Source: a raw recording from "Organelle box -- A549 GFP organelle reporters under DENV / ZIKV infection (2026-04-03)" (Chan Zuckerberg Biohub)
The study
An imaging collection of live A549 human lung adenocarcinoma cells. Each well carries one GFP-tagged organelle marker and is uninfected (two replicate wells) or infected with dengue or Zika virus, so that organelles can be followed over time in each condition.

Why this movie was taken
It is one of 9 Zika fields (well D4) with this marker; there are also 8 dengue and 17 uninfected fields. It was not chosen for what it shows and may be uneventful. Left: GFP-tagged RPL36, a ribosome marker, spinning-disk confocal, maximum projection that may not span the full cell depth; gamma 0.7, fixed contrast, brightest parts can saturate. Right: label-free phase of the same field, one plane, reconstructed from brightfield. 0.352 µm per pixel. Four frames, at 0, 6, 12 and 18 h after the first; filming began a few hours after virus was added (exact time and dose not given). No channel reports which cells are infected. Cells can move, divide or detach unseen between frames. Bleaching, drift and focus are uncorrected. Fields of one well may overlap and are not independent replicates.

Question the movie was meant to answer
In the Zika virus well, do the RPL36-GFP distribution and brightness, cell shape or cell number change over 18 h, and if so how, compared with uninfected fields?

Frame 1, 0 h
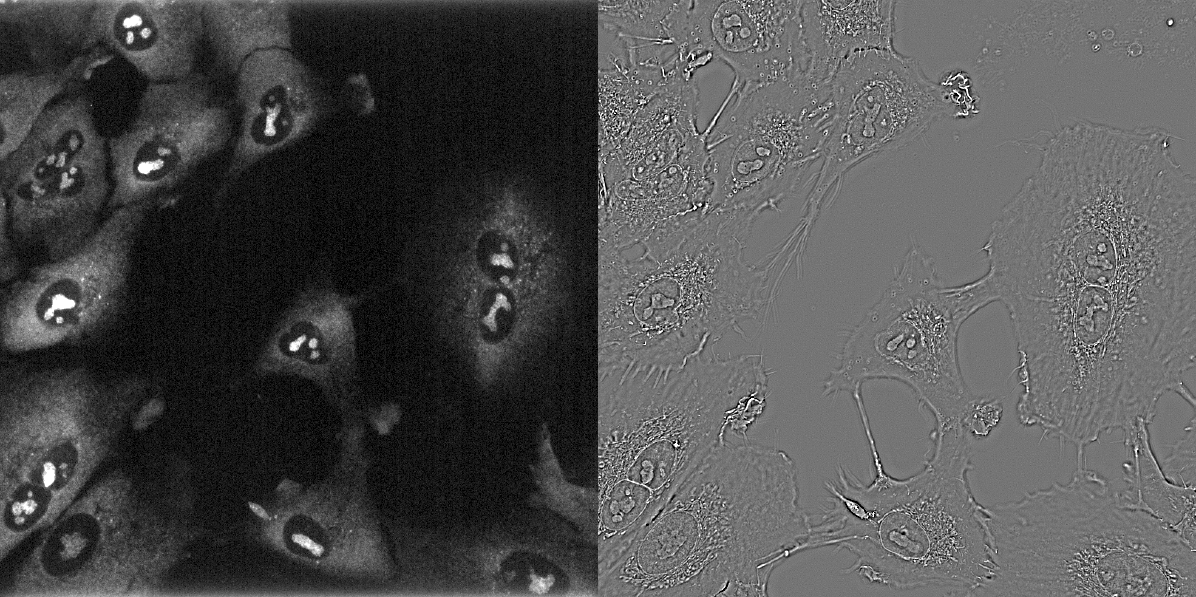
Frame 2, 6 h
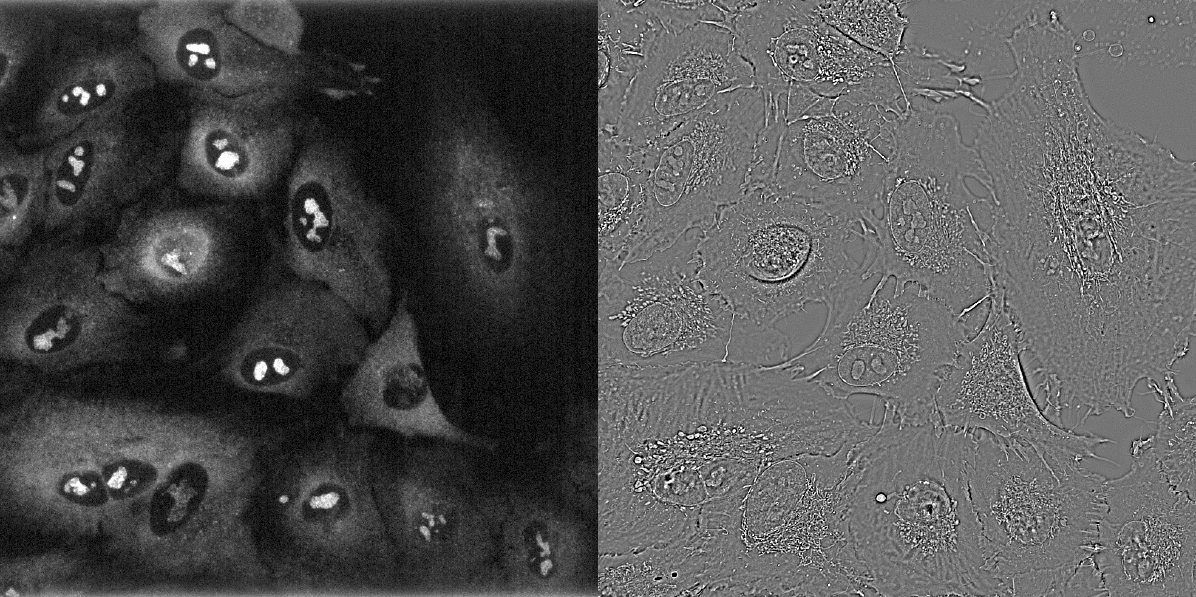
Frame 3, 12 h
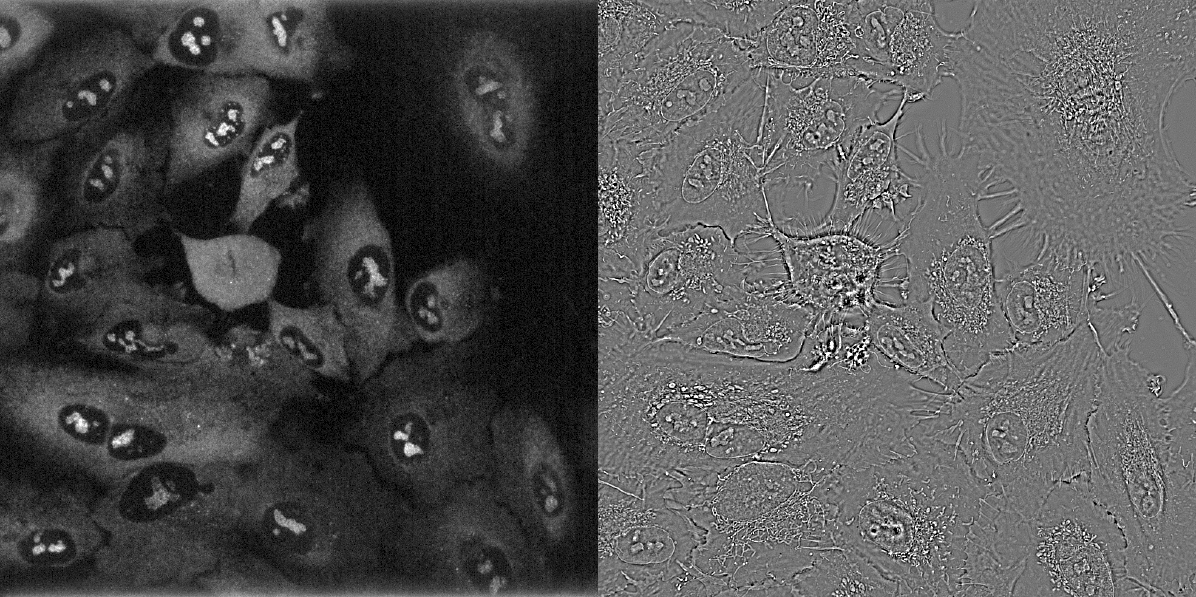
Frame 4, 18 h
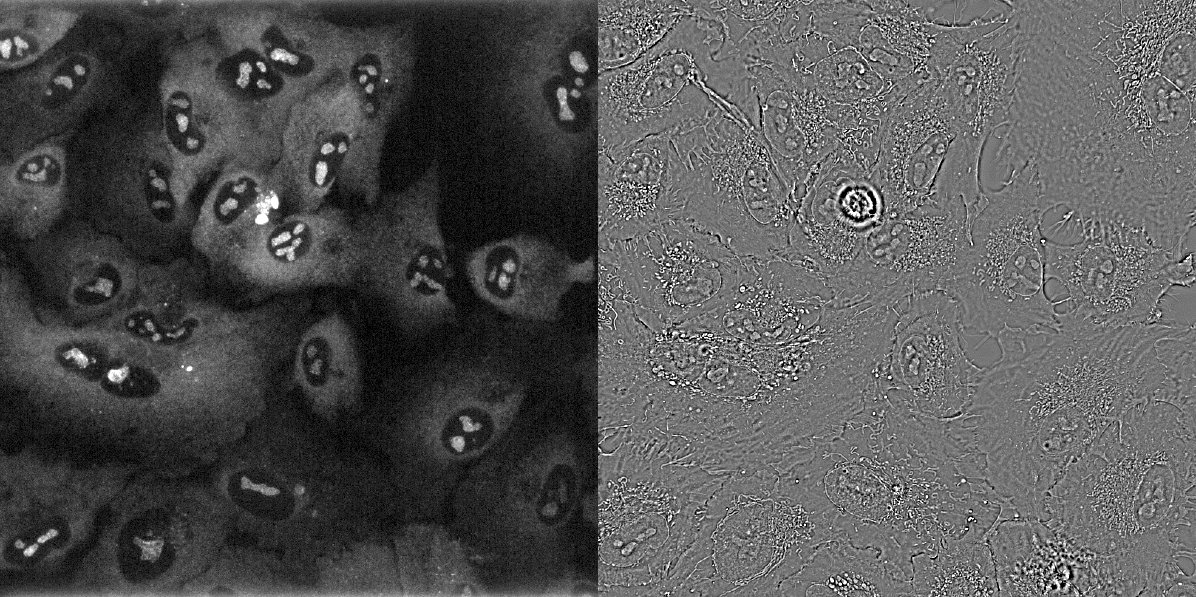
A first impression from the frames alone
A bent nucleus curves around a juxtanuclear zone that goes from ribosome-bright to ribosome-poor. Seen: at 12 h a curved nucleus with nucleoli strung along it borders a round body about 5 µm wide that is slightly richer in RPL36-GFP than its cytoplasm. At 18 h a similarly curved nucleus faces a patch about 6 µm wide at roughly half the nearby cytoplasmic signal, in a zone that is granular in phase. Established: flavivirus replication compartments gather beside the nucleus, and curved nuclei around them have been described in Zika-infected cells; virus-altered ER largely lacks ribosomes in infected glioblastoma cells [PMC8435300]. Inference: a replication site could both push ribosomes aside and indent the nucleus, but a crowded Golgi or centrosome region, vacuoles or a faulty division could too. A vaguer dim patch occurs in an uninfected cell. That both frames show the same cell is likely, not certain.

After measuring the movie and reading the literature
Bent nucleus beside a locally ribosome-poor zone
In one cell of a Zika-exposed well, a bent nucleus cups a small zone whose ribosome signal is high at 12 h and low at 18 h, but uninfected cells in one control field have dim zones beside the nucleus that are at least as deep, so the dim zone alone is no sign of infection.

First, what could not be tested: no marker shows which cells are infected, no z-stack or organelle label exists, and blind scoring across conditions failed. Neither a viral cause nor enrichment in Zika fields is shown or excluded.

One cell (1 of 1 followed, one transition) has a clearly bent nucleus. At 12 h it curves round a body about 5 µm wide that is 1.2-1.5 times richer in RPL36-GFP than its cytoplasm. At 18 h what is probably the same cell has a dim zone in the notch: 0.48 of the cytoplasm to its right, 0.71 of its surroundings' median, but equal to the cytoplasm above it (19.4 against 20.6). The first reader's 'half' is right on one side only. Noise and saturation do not explain it. Maximum projection, cell thickness and the bright binucleate neighbour could produce part or all of both the bright and the dim appearance.

Dim zones beside nuclei also occur without virus. In one uninfected field, four cell-frames from at least two cells gave ratios of 0.47-0.64, all deeper than the target, and dim patches are visible at 6, 12 and 18 h. They were chosen because they looked dim, and only one of these nuclei is notched, its zone lying beside the notch. So a dim zone is not specific to infection, but the full combination was not seen in the three uninfected movies. It was seen in one cell of ZIKV_2 (0.70).

Two measurements went against the ordinary reading. At eight hand-marked concave sites in uninfected cells, only two had ratios at or below 0.71, one of them smooth and near an edge, while both 18 h Zika sites, chosen for their dimness, did. And phase-granular cytoplasm was brighter in GFP in 12 of 12 movie-frames, so I no longer argue that granular organelle zones generally exclude ribosomes. I have lowered the ordinary reading to about 60% and raised the viral one to about 27%.

The nearest paper opened, PMC8699624, reports bean-shaped nuclei beside the Zika compartment in SNB19 cells by 24 h; PMC8435300 reports virion-bearing ER devoid of ribosomes. If viral, the main parts are thus known, and only the bright-to-dim ribosome change would be new. It rests on two frames of one cell with uncertain identity and thickness. The archive reports nothing on it. Staining the same cell for double-stranded RNA, ER and Golgi, with a z-stack, would settle it.

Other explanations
1. Zika replication compartment that displaces ribosomes and bends the nucleus: about 27%. For: virus well, plausible timing; concave 'bean-like' nuclei beside the viroplasm in PMC8699624; ribosome-free virion-bearing ER in PMC8435300; a similar bent-nucleus cell in ZIKV_2 (0.70), and no uninfected cell found with both a deep curve and an enclosed dim zone. Against: dim zones as deep without virus; no infection marker; the zone was ribosome-bright at 12 h; open to dim cytoplasm above. Tests needed: double-stranded RNA, envelope and ER stains; cannot be run.
2. Thin cytoplasm, maximum projection or neighbour overlap alone: about 10%. For: patch equals cytoplasm above. Against: weak rim and granular phase. Test needed: z-stack; unavailable.
3. Faulty division or vacuoles: about 3%. Against: no smooth vacuoles like those in DENV_2 at 18 h, and signal above nucleoplasm.
If the cells at 12 and 18 h differ, there is no transition under any reading.

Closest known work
PMC8699624 (opened): nearest. In Zika-infected SNB19 cells a compact, mostly toroidal compartment forms beside the nucleus (23% of infected cells at 12 h, 79% at 24 h), the nucleus is typically concave and 'bean-like', and centrosome and Golgi are associated. Same: bent nucleus around a juxtanuclear zone. Differs: SNB19 not A549, virus and ER stained, no ribosome readout in the passages read.
PMC8435300 (opened): EM of infected glioblastoma; virion-bearing ER devoid of ribosomes, but some factory membranes keep ribosomes. Nanometre scale, fixed.
PMC10754076 (opened): live imaging of perinuclear Zika compartments, main ones 50-300 µm², smaller clusters below 50; the target patch is about 28 µm². ER marker.
PMC13517270 (opened): NS3 alone builds a juxtanuclear compartment.
PMC10766649 (opened): flavivirus cytoskeleton reorganisation, includes A549; no bent nucleus or ribosomes in the passages read.
PMC7290758 (abstract only): Golgi and centrosome distribution in uninfected human cells.
Left as new: only the bright-to-dim RPL36 change in one cell, unproven.

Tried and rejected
Automatic nuclear segmentation: leaked into gaps and cytoplasm, counts not used, although it outlined the target at 18 h (solidity 0.64); a first version crashed. Automatic dim-blob scan: missed the target, mostly found cell borders. Randomised hidden-label gallery: 35 nuclei, most Zika cells and the target missing, so no frequency. Idea that granular organelle zones generally exclude ribosomes: rejected, opposite in 12 of 12 movie-frames (local thickness may explain the sign). My earlier statement that granular zones lie beside most A549 nuclei was not counted and is withdrawn. The enrichment test (blind scoring across conditions) was not achieved; all comparisons were hand-picked and unblinded. Some disc ratios move with a 4 px shift (for the uninfected 12 h cell 0.47-0.90; target 0.63-0.87).

